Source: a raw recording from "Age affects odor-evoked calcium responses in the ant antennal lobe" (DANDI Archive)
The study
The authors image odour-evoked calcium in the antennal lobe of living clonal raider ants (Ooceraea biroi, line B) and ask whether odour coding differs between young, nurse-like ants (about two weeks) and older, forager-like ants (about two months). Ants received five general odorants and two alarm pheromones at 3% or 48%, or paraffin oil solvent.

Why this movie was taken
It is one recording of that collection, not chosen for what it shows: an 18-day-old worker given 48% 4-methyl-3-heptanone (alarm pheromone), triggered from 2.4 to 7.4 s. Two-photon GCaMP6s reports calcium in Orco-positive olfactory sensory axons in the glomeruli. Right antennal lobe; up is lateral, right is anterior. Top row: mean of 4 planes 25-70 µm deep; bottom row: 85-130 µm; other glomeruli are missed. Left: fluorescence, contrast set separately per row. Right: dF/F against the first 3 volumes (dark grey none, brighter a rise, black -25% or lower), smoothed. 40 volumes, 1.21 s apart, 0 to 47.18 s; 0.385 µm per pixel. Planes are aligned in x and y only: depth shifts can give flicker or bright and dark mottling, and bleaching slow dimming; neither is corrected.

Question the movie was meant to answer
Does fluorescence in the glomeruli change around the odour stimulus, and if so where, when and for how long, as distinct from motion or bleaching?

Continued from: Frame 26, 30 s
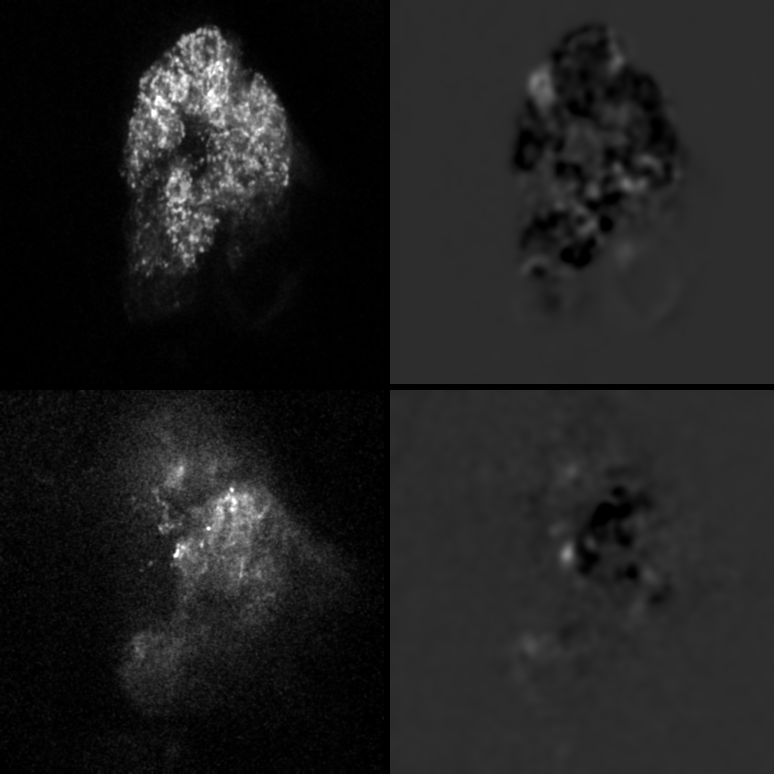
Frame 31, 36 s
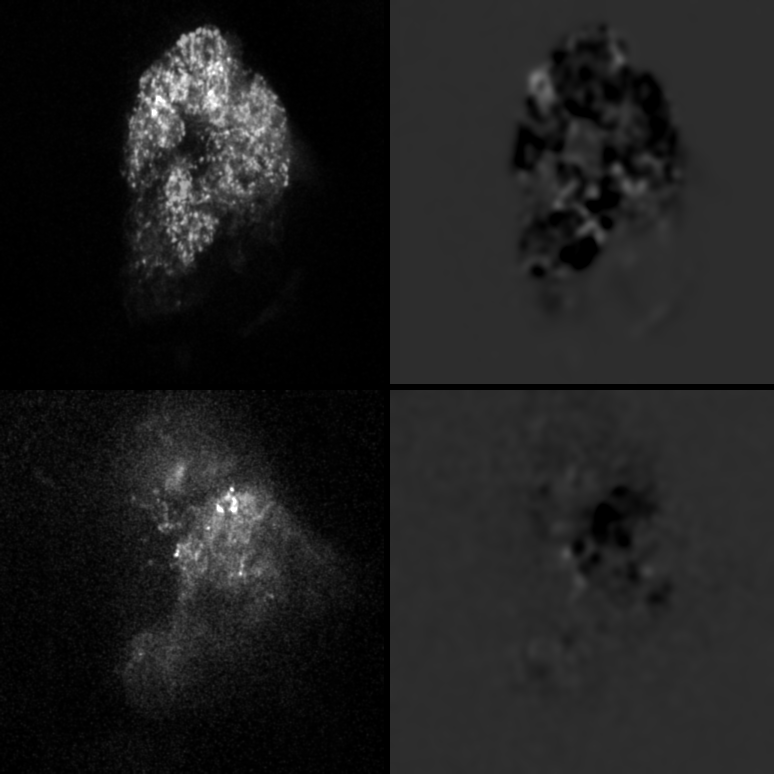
The deep axons' probable pheromone response nearly vanishes almost 29 s after the trigger ended, whereas the shallow posterior-lateral patch stays about 30% above baseline. The deep posterior puncta hold at 40-50% from 31 to 35 s and leave about 20% by 36 s. Slowly clearing calcium accounts for the fading best. Puncta on the lateral side of the same cluster sharpen and brighten, but within an area still below baseline, so those are probably tissue shifting in depth rather than newly active axons, and some of the last step down may be displacement too.

The different durations suggest that two sets of axons follow the odour differently, although a tilt could be adding to the shallow rise.

The weak medial-posterior rise seen at 30 s also fades, arguing against late sustained input there.

Elsewhere in the shallow lobe, the circular outline anterior to the medial cluster weakens, returns as an arc at 34 s and fades again, without its interior filling. Losses beside it deepen at 31 s, then ease and return, too reversibly for bleaching.

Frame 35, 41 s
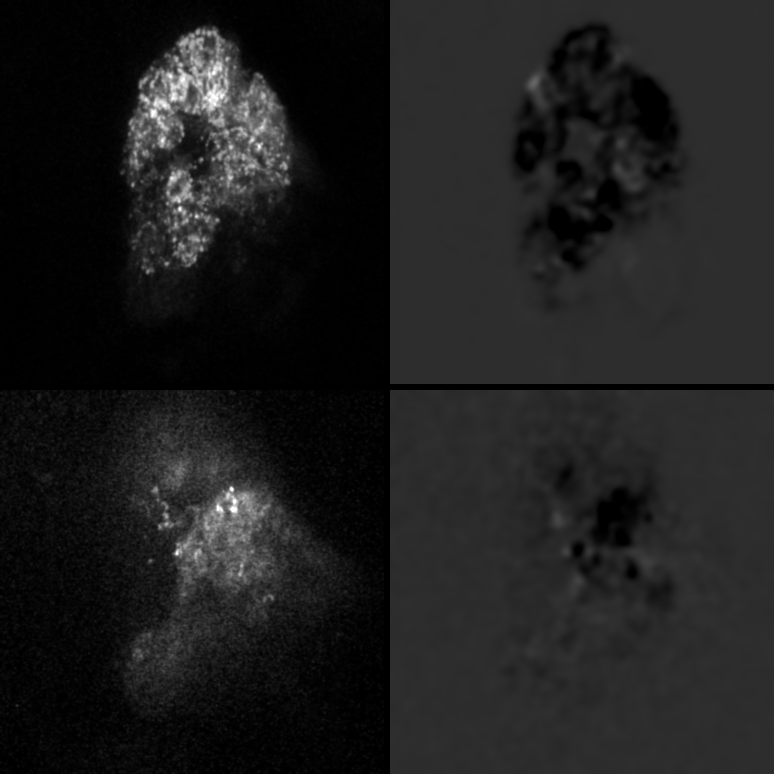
The deep axons' probable pheromone response has nearly run out almost 34 s after the trigger ended: the posterior puncta flicker between about 20 and 40% above baseline, then drop below 10% by 41 s. The shallow posterior-lateral patch still holds a rise of about 20%, smaller in this volume, so its calcium may be outlasting theirs or a lasting tilt may be adding to it.

The lobe keeps moving through depth. Losses across the shallow glomeruli ease at 38 s, return within one volume at 39 s and change pattern again at 41 s. Bleaching may lower the average, but it cannot produce that recovery.

By 41 s the loss in the anterior-lateral glomerulus has merged into one nearly solid patch. Taken alone, this could mean falling axonal calcium, but outlines sharpen there and in the medial cluster, where small rounded profiles replace continuous terminal texture. A new cross-section is therefore likelier than inhibition.

Deeper, an elongated posterior-lateral spot brightens at 40 s, then falls below baseline one volume later as a nearby string of varicosities comes into clearer view. GCaMP6s should decay more slowly, so these axons probably swapped places in the sampled planes rather than firing.

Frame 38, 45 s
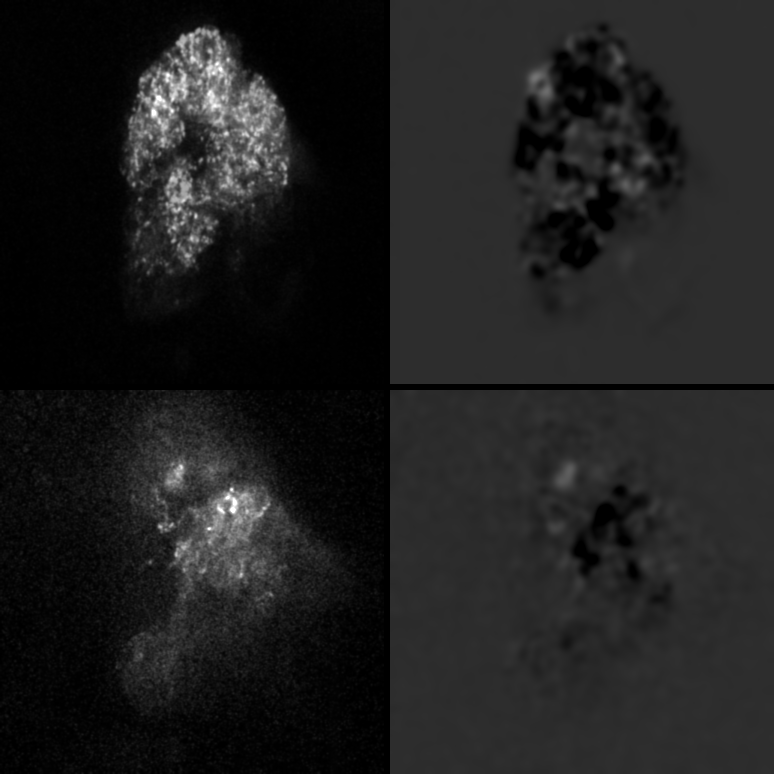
The deep posterior puncta have returned almost to baseline more than 37 s after the pheromone trigger ended, closing their probable response, while the shallow posterior-lateral patch still holds a rise of a quarter or so. Its slight strengthening again here comes with a shift, so a tilt may be adding to any remaining calcium.

The lobe drifts to another depth. Little changes at 42 s. By 44-45 s the solid loss in the anterior-lateral glomerulus breaks into dark and light spots, new losses open lateral to the core, and the sharp rounded profiles in the medial cluster give way to continuous terminal texture. Losses that fragment while others appear argue against the inhibition considered at 41 s, and bleaching would not rearrange them. Shallow terminals anterior-medial to the core gain weak rises beside these losses, consistent with a tilt.

Deeper, the posterior-lateral spot that fell below baseline at 41 s recovers and becomes the brightest deep rise by 45 s. Spontaneous firing there is possible, but the nearby string of varicosities fades as it brightens, so the two structures are probably trading places in the sampled planes again.

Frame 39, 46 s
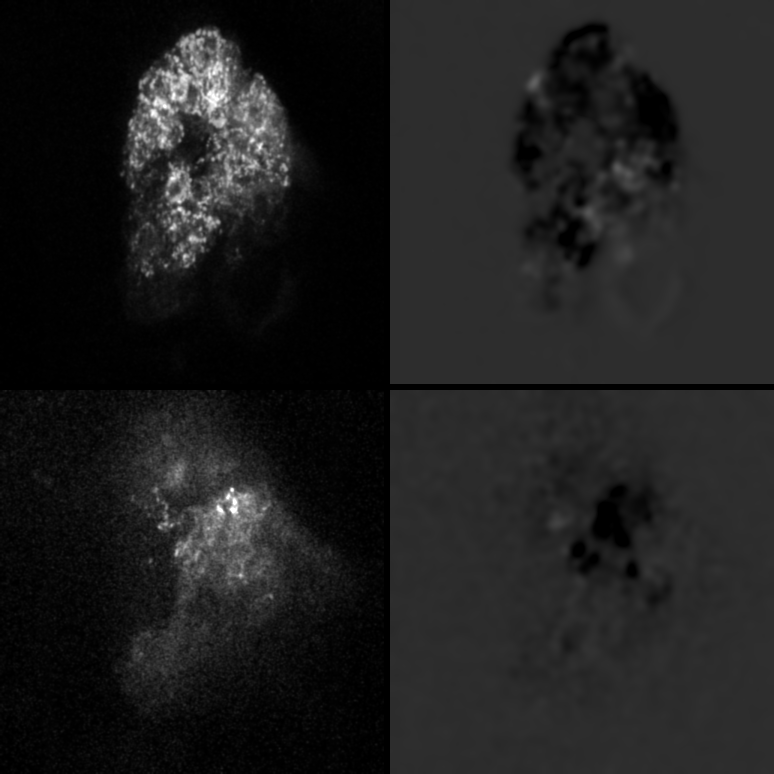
The lobe returns toward an earlier depth almost 39 s after the pheromone trigger ended, and the deep posterior puncta now sit at baseline. Shallow glomerular outlines sharpen, and the circular outline anterior to the medial cluster reappears as a faint rim with an unfilled interior. The anterior-lateral glomerulus regains a solid loss, as at 41 s, and the most lateral one a rim of loss, as at 23 s, while losses along the medial cluster's anterior edge give way to a weak rise. Recurring patterns suit a brain revisiting displaced positions better than bleaching or fresh changes in axonal calcium.

Deeper, the posterior-lateral spot loses its rise within one volume while the nearby varicosities persist, so swapped axons remain likelier than spontaneous firing.

Across the recording, two small groups of axons, the deep posterior puncta and the shallow posterior-lateral patch, rose during the odour and outlasted many shifts that erased every other rise. They are probably this ant's input from 4-methyl-3-heptanone. The deep return to baseline completes a transient of about half a minute, whereas the shallow patch is still raised. Movement could hide other weak or brief inputs, and other glomeruli lie outside the sampled planes.

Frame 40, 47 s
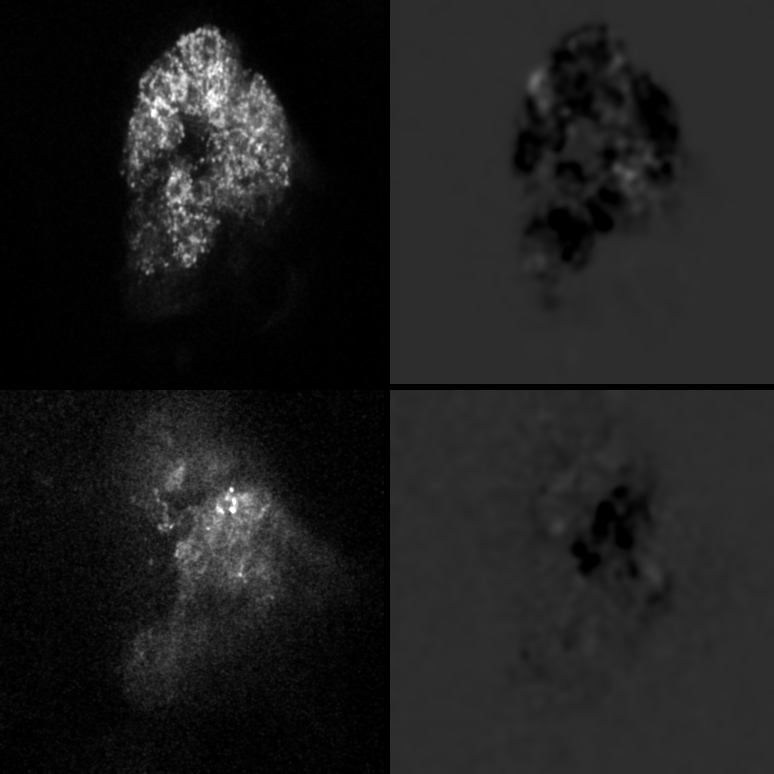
The deep axons that probably answered the pheromone end at baseline, almost 40 s after the trigger ended, while the shallow posterior-lateral patch finishes about 20% above its start even though the lobe as a whole has lost about 14%. Calcium lasting that long in one input is possible, but a lasting tilt may contribute by now.

The lobe shifts once more in this last volume. The weak rise along the medial cluster's anterior edge turns to deep loss, the losses inside the cluster merge, and the circular outline anterior to it disappears. An arc of loss also opens along the glomerulus just medial to the core, while the most lateral glomerulus's rim of loss breaks up. Bleaching would not redraw outlines this way, and a synchronized fall in axonal calcium would not ease one loss as others deepen, so displacement remains likelier.

The weak rise anterior-medial to the core persists, as a lasting tilt would allow. Deeper, the posterior-lateral spot looks sharper but stays near baseline, so its axons are probably just better focused.

The recording therefore supports a sparse, probable input from 4-methyl-3-heptanone in two places, with the 6 s medial rise best explained by movement.

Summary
Olfactory neurons in this ant's antenna carry odour information to the lobe, where axons sharing a receptor typically converge on one glomerulus. GCaMP6s reports calcium in these incoming axons, not the lobe's output. By 2 s, as the trigger began, the lobe was already shifting. Two small groups of axons then brightened together at 7 s, about 5 s after the trigger. Deep posterior puncta more than doubled by 8 s, peaked near 130% above baseline at 12 s, passed below half of that at 28 s and were back near baseline by 41-45 s. A shallow posterior-lateral patch, about 9 µm across, was roughly 30% up from 10 s and still about 20% up at the end. A deep anterior-medial glomerulus rose less steadily, most at 8 s. A rise along the medial cluster's anterior edge at 6 s collapsed at 7 s and recurred at 16, 19 and 22 s as anatomy changed. Elsewhere, losses deepened and eased too quickly for bleaching alone, though the lobe lost about 14% overall.

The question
Yes, probably, in two places. The deep puncta and the shallow posterior-lateral patch rise from 7 s, during delivery, and persist through repeated shifts; the rises remain when volumes are compared with earlier ones of similar anatomy. In the same ant, a second recording with this odour brightens the corresponding spots, while paraffin oil brightens neither lastingly, although the lobe moves then too. The deep response lasts about half a minute; the end of the shallow one is not seen. The 6 s medial rise is best read as movement: its edge also flickers in paraffin oil. The remaining losses combine displacement with possible bleaching. An odour-evoked displacement is not fully excluded, and weak, brief or unsampled inputs could be missed.

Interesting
1. The deep posterior varicosities brighten within two or three volumes but fade over about 30 s, longer than the 5 s trigger. Prolonged firing, lingering pheromone or slow clearance could each explain this; drifting bright varicosities are less likely because a second trial repeats the site and solvent does not. Confidence in an odour response is moderate to high. A calcium-insensitive second label, analysed plane by plane, and a sensor for odour at the antenna would separate these.

2. The shallow posterior-lateral patch keeps its rise to 47 s while most glomeruli lose signal. It is probably one small responding glomerulus, with a tilt perhaps prolonging the rise: in the ant's second trial the patch reaches about 50% and returns to baseline by the end. Confidence in the response is moderate to high, in its full duration low. Three-dimensional registration should remove only the late part if tilt contributes, and silencing the antennal nerve should abolish the rise.

3. The lobe revisits similar cross-sections, with shifts often reversing within one or two volumes. Muscle contraction or haemolymph pumping could drive this, though the cause is a guess; movement itself is fairly certain. Because the lobe also moves with paraffin oil, alarm arousal is not established. Faster imaging alongside recordings of the heart and muscles, with odour and solvent compared, could test this.

